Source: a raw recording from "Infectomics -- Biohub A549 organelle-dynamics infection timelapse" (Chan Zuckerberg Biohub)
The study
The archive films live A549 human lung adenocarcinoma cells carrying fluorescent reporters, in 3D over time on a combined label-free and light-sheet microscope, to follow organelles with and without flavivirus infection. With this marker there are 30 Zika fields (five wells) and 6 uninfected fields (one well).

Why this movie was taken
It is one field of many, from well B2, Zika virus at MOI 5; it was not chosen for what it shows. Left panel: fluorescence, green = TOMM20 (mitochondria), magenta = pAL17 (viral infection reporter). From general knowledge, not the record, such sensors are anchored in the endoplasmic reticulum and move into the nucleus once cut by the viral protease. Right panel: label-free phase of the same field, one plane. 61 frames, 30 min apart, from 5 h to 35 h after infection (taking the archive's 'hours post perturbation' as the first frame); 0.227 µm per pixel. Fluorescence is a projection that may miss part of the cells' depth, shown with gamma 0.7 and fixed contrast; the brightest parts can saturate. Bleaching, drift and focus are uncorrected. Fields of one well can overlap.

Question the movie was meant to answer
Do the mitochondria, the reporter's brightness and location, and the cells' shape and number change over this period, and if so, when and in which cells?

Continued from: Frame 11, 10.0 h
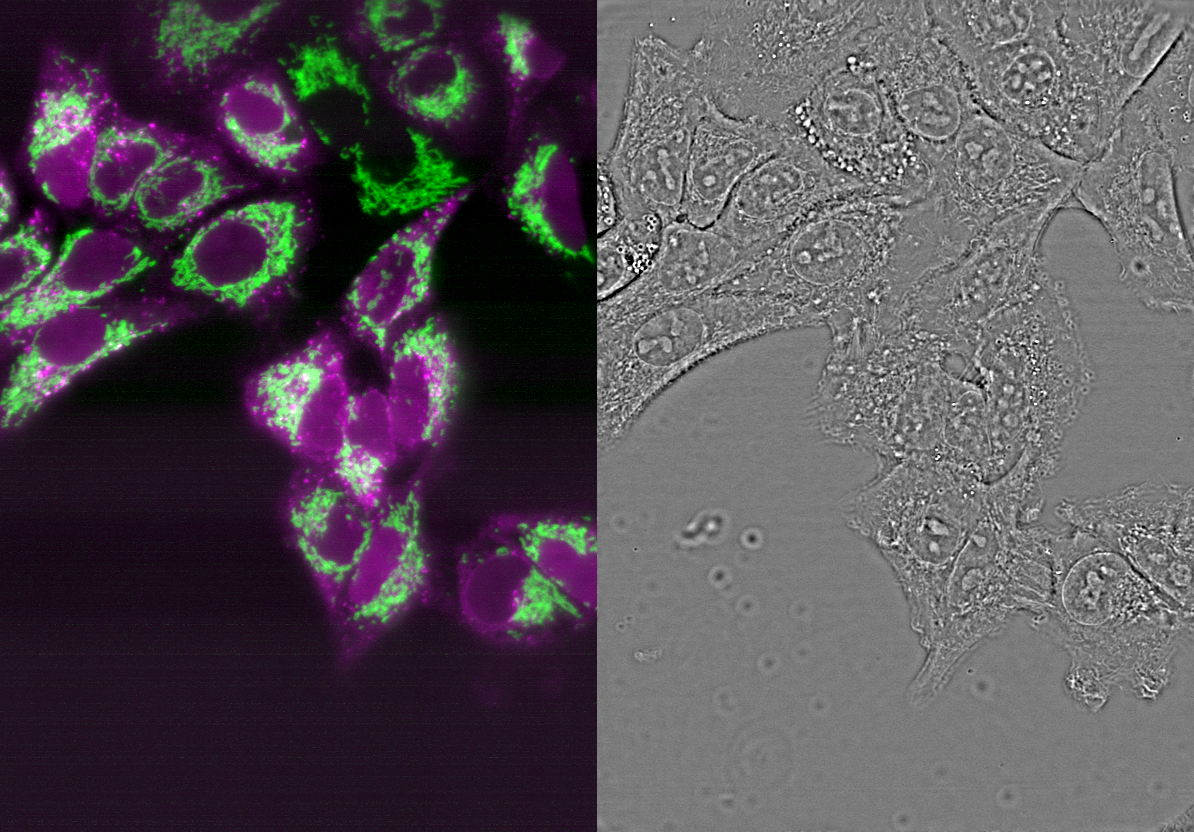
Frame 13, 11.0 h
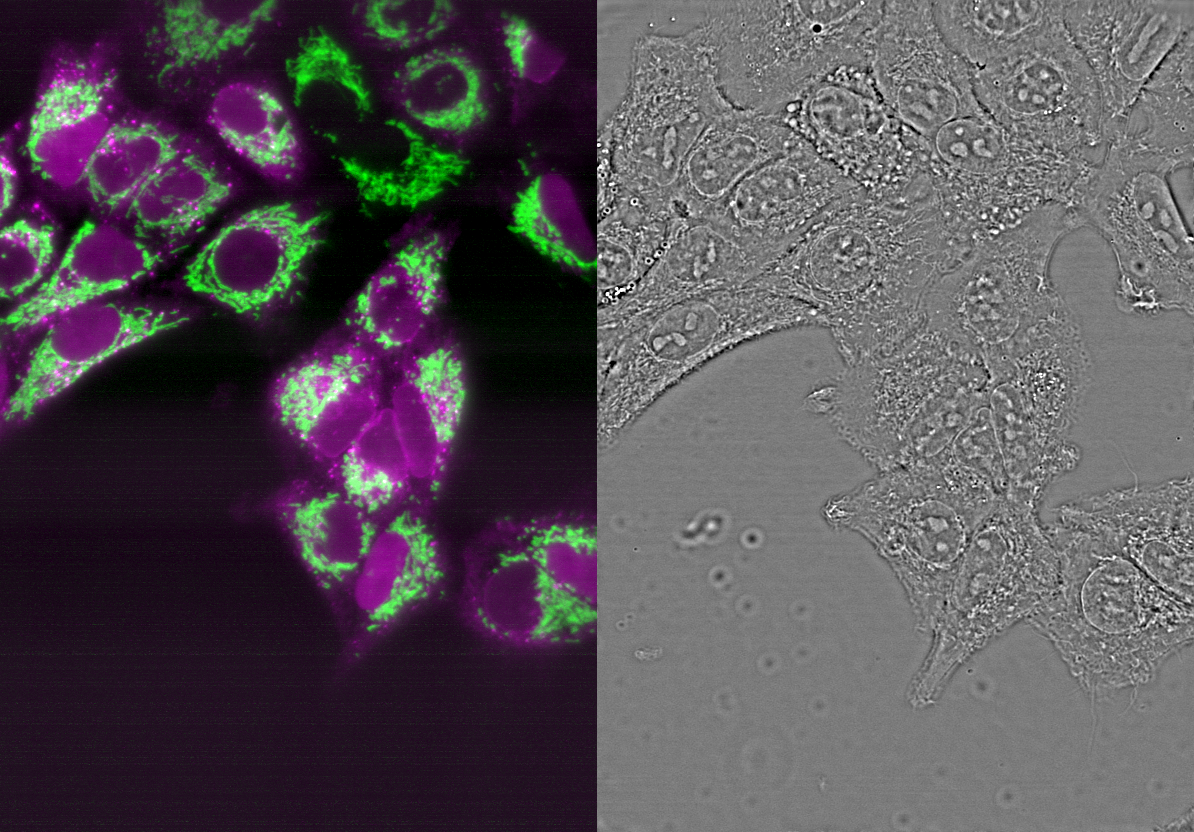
The cells remain in interphase, remodelling contacts and edges without new rounding or division, while probe continues to build up in a few nuclei. In the right-hand cell of the lower central pair, nuclear reporter is now almost twice the level around its mitochondria, up from 1.4 times an hour ago, and the cell has not divided. Protease release from ER membranes is the likeliest cause, though nuclear reshaping could add to it. The upper-left sheet cell is brightening too, but it divided at 8 h, so reimport could still contribute there. The granular sheet cell is not following: its nucleus stays dimmer than its cytoplasm.

The uppermost central daughter has broadened from a spindle into a flatter cell. Its nucleus is rounder, and most mitochondria now lie on the side facing the upper sheet, probably repositioned along microtubules as it spread. The trio below keeps its nuclei together and mitochondria outward, so this polarity is outlasting the first hours after division and is probably maintained by their contacts.

The free edge is dynamic: the left side of the trio has withdrawn, leaving a small fragment on the substrate, while the lower-right pair has exchanged its ruffled lobes for a smoother margin with fine retraction fibres. Mitochondria remain threadlike in the large flat sheet cell.

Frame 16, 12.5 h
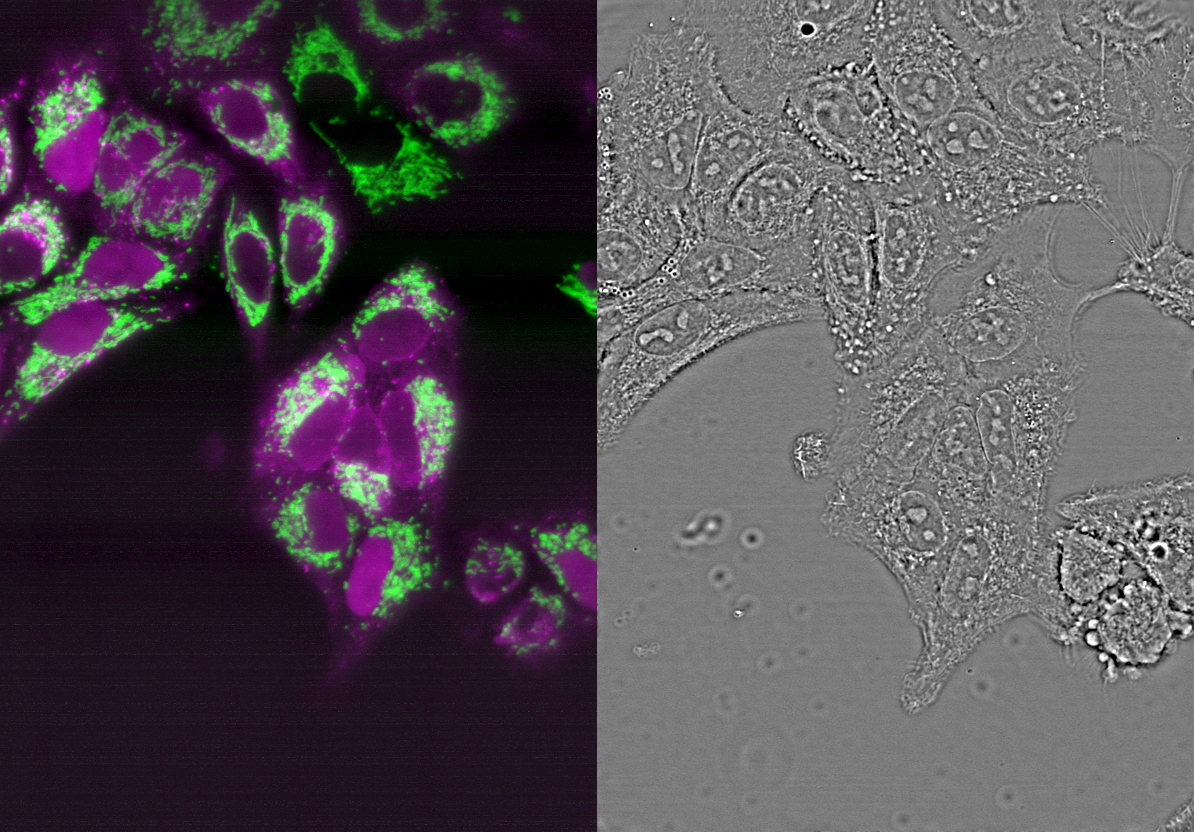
Cells are still dividing normally at 12.5 h, so infection has not stopped the cycle across this field, yet probe is now accumulating in several nuclei. The large flat sheet cell rounded by 11.5 h, its reporter leaving a dark centre as the nuclear outline disappeared. By 12 h it had split into two slim daughters, and by 12.5 h mitochondria closely encircle each nucleus, with weak reporter inside. Its mitochondria shortened but stayed more wormlike than in earlier mitoses, so fragmentation varies between cells.

One cell of the lower-right pair rounded by 12 h and is now two blebbing bodies, each with mitochondria. Division is the likely reading; respreading would exclude death.

In the lower central pair the right-hand nucleus now holds more than twice the reporter found around its mitochondria. By 12 h the upper-left sheet cell had gone from about level to 1.6 times, and the elongated left-edge cells and the close sheet pair have begun to rise. These changes come in interphase and several hours after any earlier division, so protease release is more likely than reimport.

The uppermost central cell caps its smooth nucleus with mitochondria facing the sheet, while the trio's outward polarity persists. Fine reporter rims edge several nuclei, suggesting some probe remains in the nuclear envelope, which is continuous with the ER.

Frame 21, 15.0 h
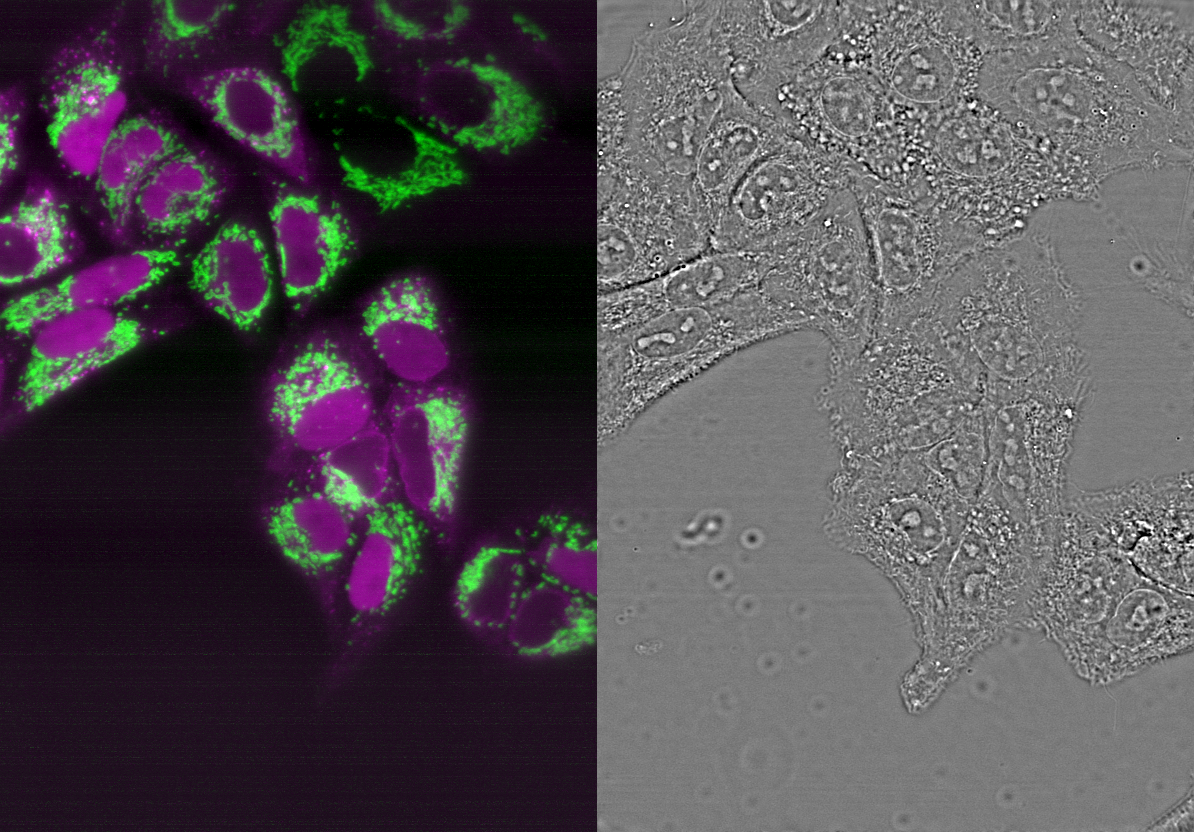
The cells are shifting reporter from cytoplasm to nucleus in much of the field, the response expected once viral protease cuts the probe from ER membranes. Since 12.5 h the nuclei of the upper-left sheet cell and the right lower-central cell have reached about 2.6 and 3.2 times their cytoplasmic level. The elongated left-edge cells, the close sheet pair and at least one slim daughter stand near twofold, left central and the other lower-pair cell near 1.5, and the uppermost central cell has only just passed its cytoplasm. Nuclei brighten while reporter around their mitochondria falls, so bleaching cannot produce this, and uninfected fields show no comparable shift. Right central, the small trio cell, the leftmost sheet cell and the granular cell keep dim nuclei, so onset differs between neighbours. The low-reporter cells remain uninformative.

The lower-right blebbing pair had respread by 13 h, with flat bodies and clear nucleoli, which confirms division. The slim sheet daughters have broadened, and their mitochondria have loosened from tight rings into branching networks. A cell cut off by the upper edge rounded briefly at 13.5 h, probably for mitosis, but its outcome is out of view.

Mitochondria stay threadlike in many cells, with no collapse or death. At the right, the tethered neighbour has withdrawn from view, its fibres detaching by about 14 h.

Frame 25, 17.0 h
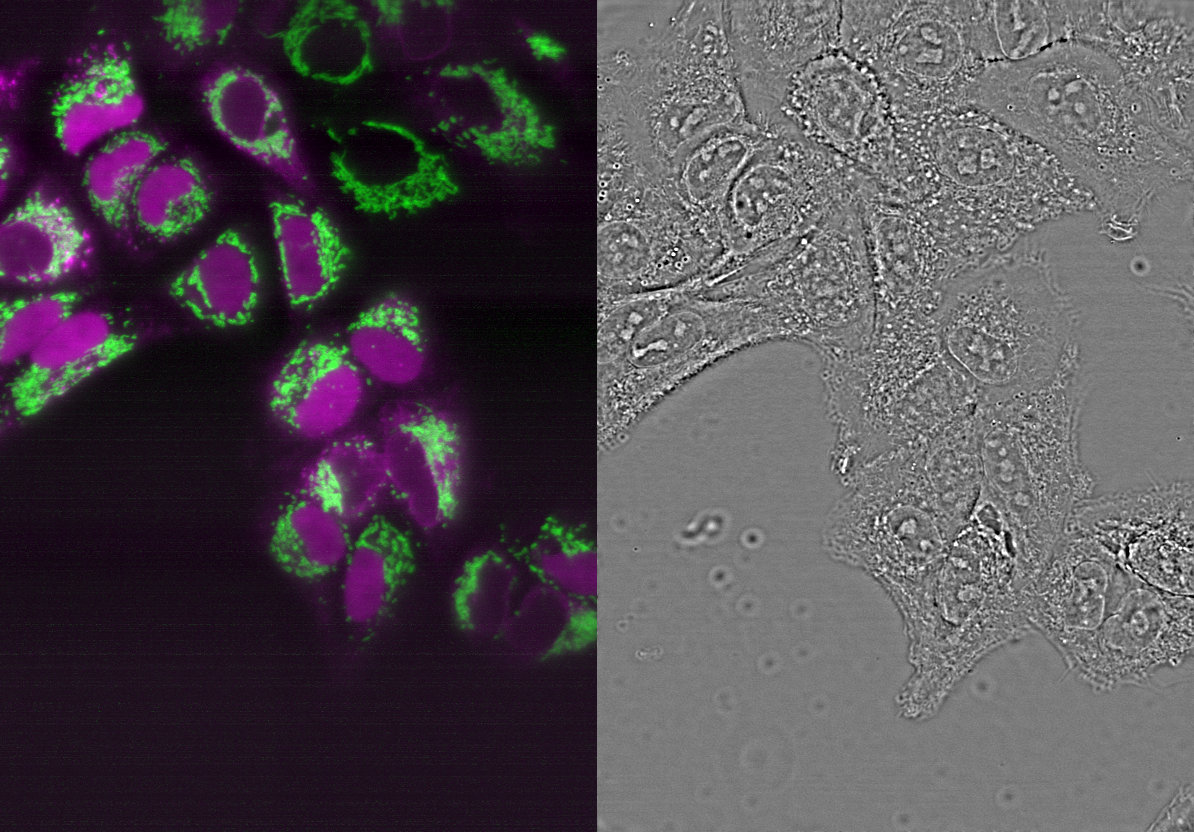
The cells stay in interphase while probe goes on moving into nuclei in most reporter-positive cells. The uppermost central nucleus rises from about 1.2 to 1.9 times its cytoplasmic level in two hours, left central from 1.5 to 2.4, one slim sheet daughter from 2.1 to 2.8, and the remaining cytoplasmic reporter keeps fading. Continued protease release explains this better than fixed differences in expression, because each cell changes against its own starting level. A minority does not respond: the small trio cell keeps a dim nucleus with a thin rim and patchy surrounding reporter, right central and the granular cell are also rimmed, and the leftmost sheet cell has a dim nucleus among perinuclear puncta. Their probe is probably still largely on ER or nuclear-envelope membranes, or in vesicles, so they may be uninfected or infected later.

Mitochondria remain threadlike in the slim sheet daughters and the low-reporter cell, with no collapse, so reporter release precedes any obvious mitochondrial change here.

Contacts are being remodelled: two elongated sheet cells have slid until their nuclei overlap, a sharp fold appeared between lower central cells by 16 h, probably overlapping or ruffling membrane, and the sheet's right edge has retracted to a knotted tip. No cell has clearly died.

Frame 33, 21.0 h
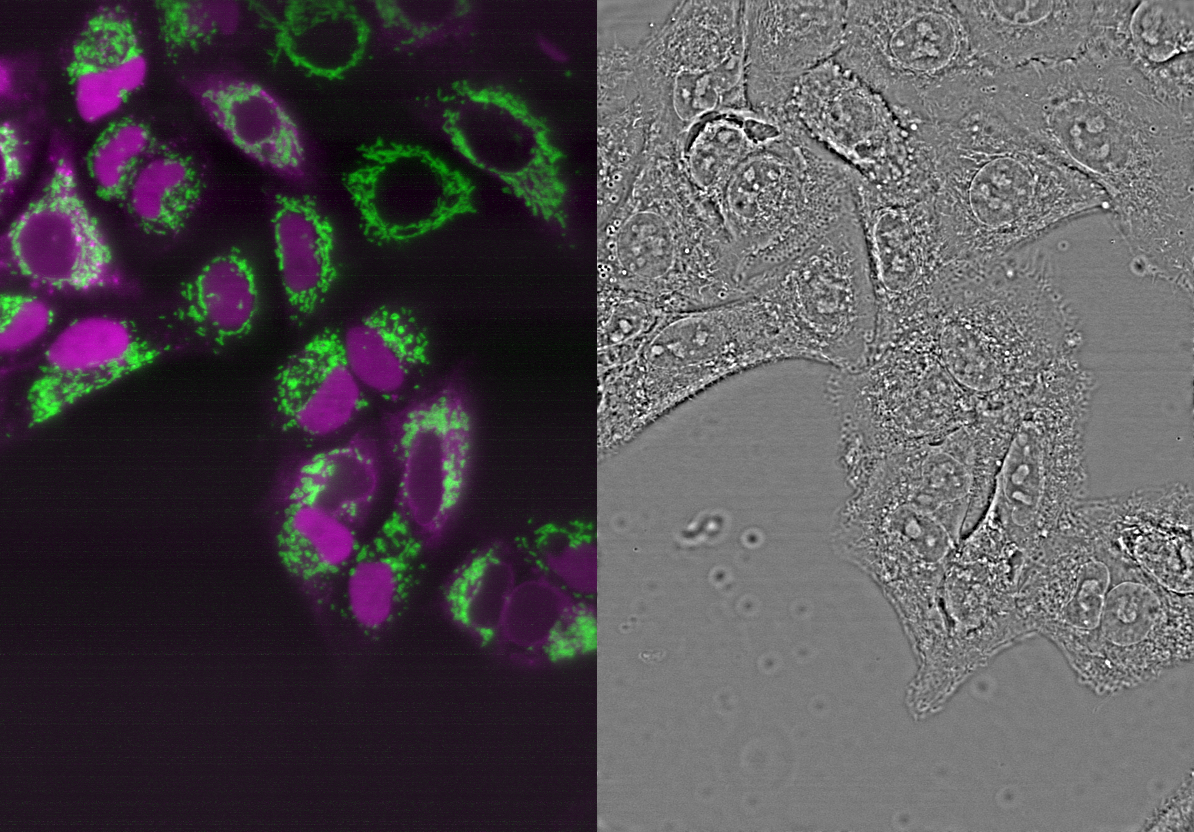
The cells stay in interphase, and those that have activated the reporter are now emptying their cytoplasm of it. Their nuclei stand about 3 to 5 times above the level around their mitochondria, compared with about 2 to 4 times at 17 h, which fits continuing release and import. Left central, the uppermost central cell and the close sheet pair also carry shorter, rounder mitochondria than at 17 h, scattered as separate dots. Neighbours without nuclear reporter keep longer elements in the same frames, so fading or focus alone is an unlikely cause; fission or swelling from infection stress is probable. The slim daughters keep longer mitochondria although their nuclei are bright, so the two changes are not tightly linked.

Right central, the small trio cell and both lower-right daughters keep dim, rimmed nuclei at about 0.6 to 0.7 of their cytoplasm. The two sheet cells whose nuclei overlapped have slid apart by about 18.5 h. The leftmost sheet cell has spread from compact to triangular, its mitochondria fanning into the new space, yet its nucleus remains dim.

Mitochondria encircle the nuclei of both low-reporter cells as open, threadlike networks. The right-hand one has spread after the knotted tip detached, and folds among the paired sheet cells shift repeatedly, probably overlapping or ruffling membrane. No cell has clearly died.

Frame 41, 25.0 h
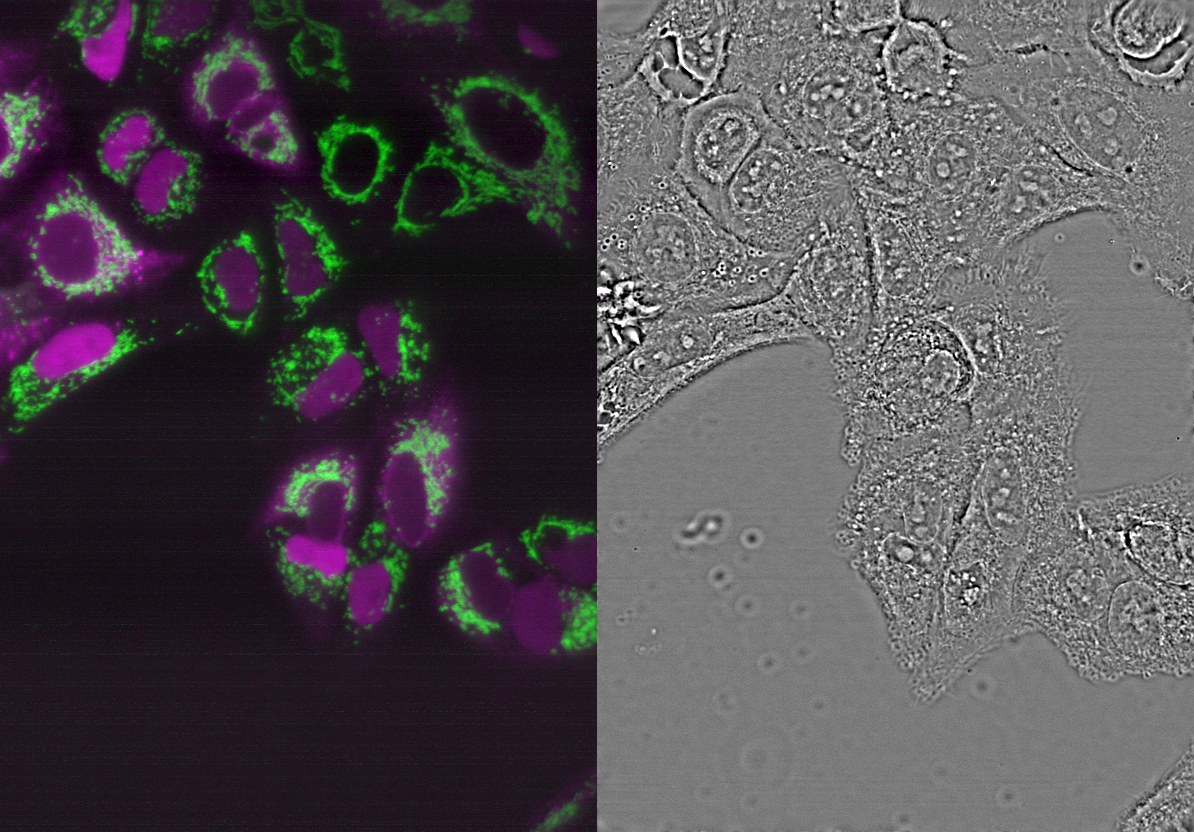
Cells are still dividing, but the first clear death has now occurred, and it struck a cell that had activated the reporter. At the left edge, the upper of the two elongated cells collapsed between 23.5 and 24.5 h into a blebbed, refractile body. Its nucleus had outshone its cytoplasm since about 12.5 h, by roughly threefold at 21 h. Its nuclear reporter and mitochondrial pattern gave way to faint, diffuse signal, consistent with membrane rupture and protein loss, and it neither rounded for mitosis nor respread. Infection is the likely cause: in A549 cells with a similar sensor, more than half died within 16 h of nuclear entry (PMC5850402). One death cannot prove it.

Divisions occur in cells without nuclear probe. The left low-reporter cell divided by 22.5 h, and its daughters carry mitochondria in tight perinuclear rings. The granular sheet cell, with its rimmed nucleus, rounded and split by 23 h; its daughters have flattened with a reporter-rich boundary between them. A low-reporter cell at the upper edge has probably just divided too.

The left and uppermost central cells keep short, rounded mitochondria. One lower-right daughter has joined the responders since about 22.5 h, its nucleus rising from 0.6 to 1.6 times its cytoplasm, while the leftmost sheet nucleus and right central remain dim.

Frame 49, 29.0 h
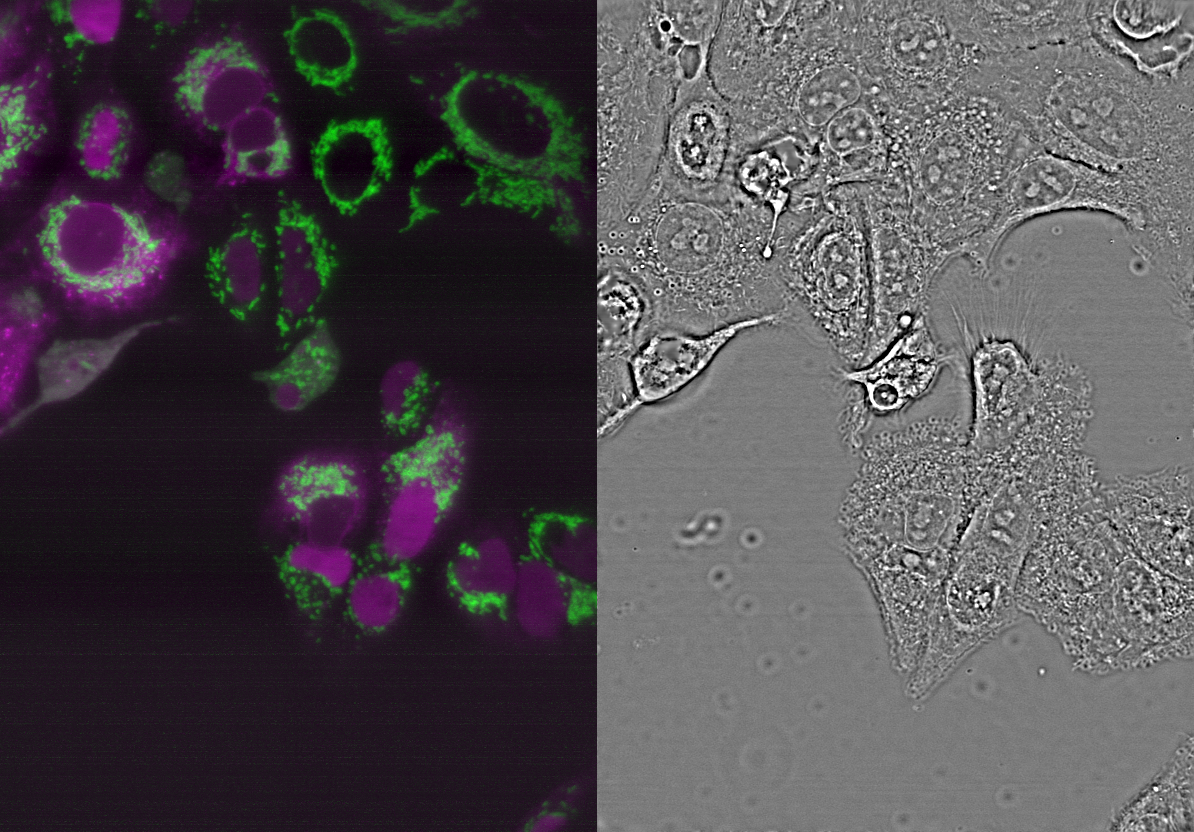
Death has become a recurring fate of cells with reporter-filled nuclei: three more collapsed between 26 and 27 h. The remaining bright-nucleus cell at the left edge lost its nuclear reporter and mitochondrial pattern by 26.5 h, shrinking to a diffuse body. The lower closely paired sheet cell and the left central cell blebbed strongly, resembling apoptosis, although the pathway is unknown. All three had moved probe into the nucleus about 12 to 14 h earlier, so death follows reporter activation with a long delay. Left central had also carried short, rounded mitochondria since 21 h, probably an early sign of stress. Its later angular shape is not recovery, because only a small reporter-filled remnant and diffuse signal remain.

Right central is now responding, late and clearly. Its rimmed, dim nucleus held 0.6 of its cytoplasmic level at 25 h, drew level by 27 h and is about twice as bright by 29 h, without rounding for mitosis. Both lower-right daughters have also filled their nuclei, the second between 25 and 27 h. This later group was either infected later or slower to make protease.

Death has opened a gap between central group and sheet, and the adjacent survivor has retracted, trailing fibres. The leftmost sheet and small trio nuclei stay rimmed, and low-reporter cells keep threadlike mitochondria, so responses differ.

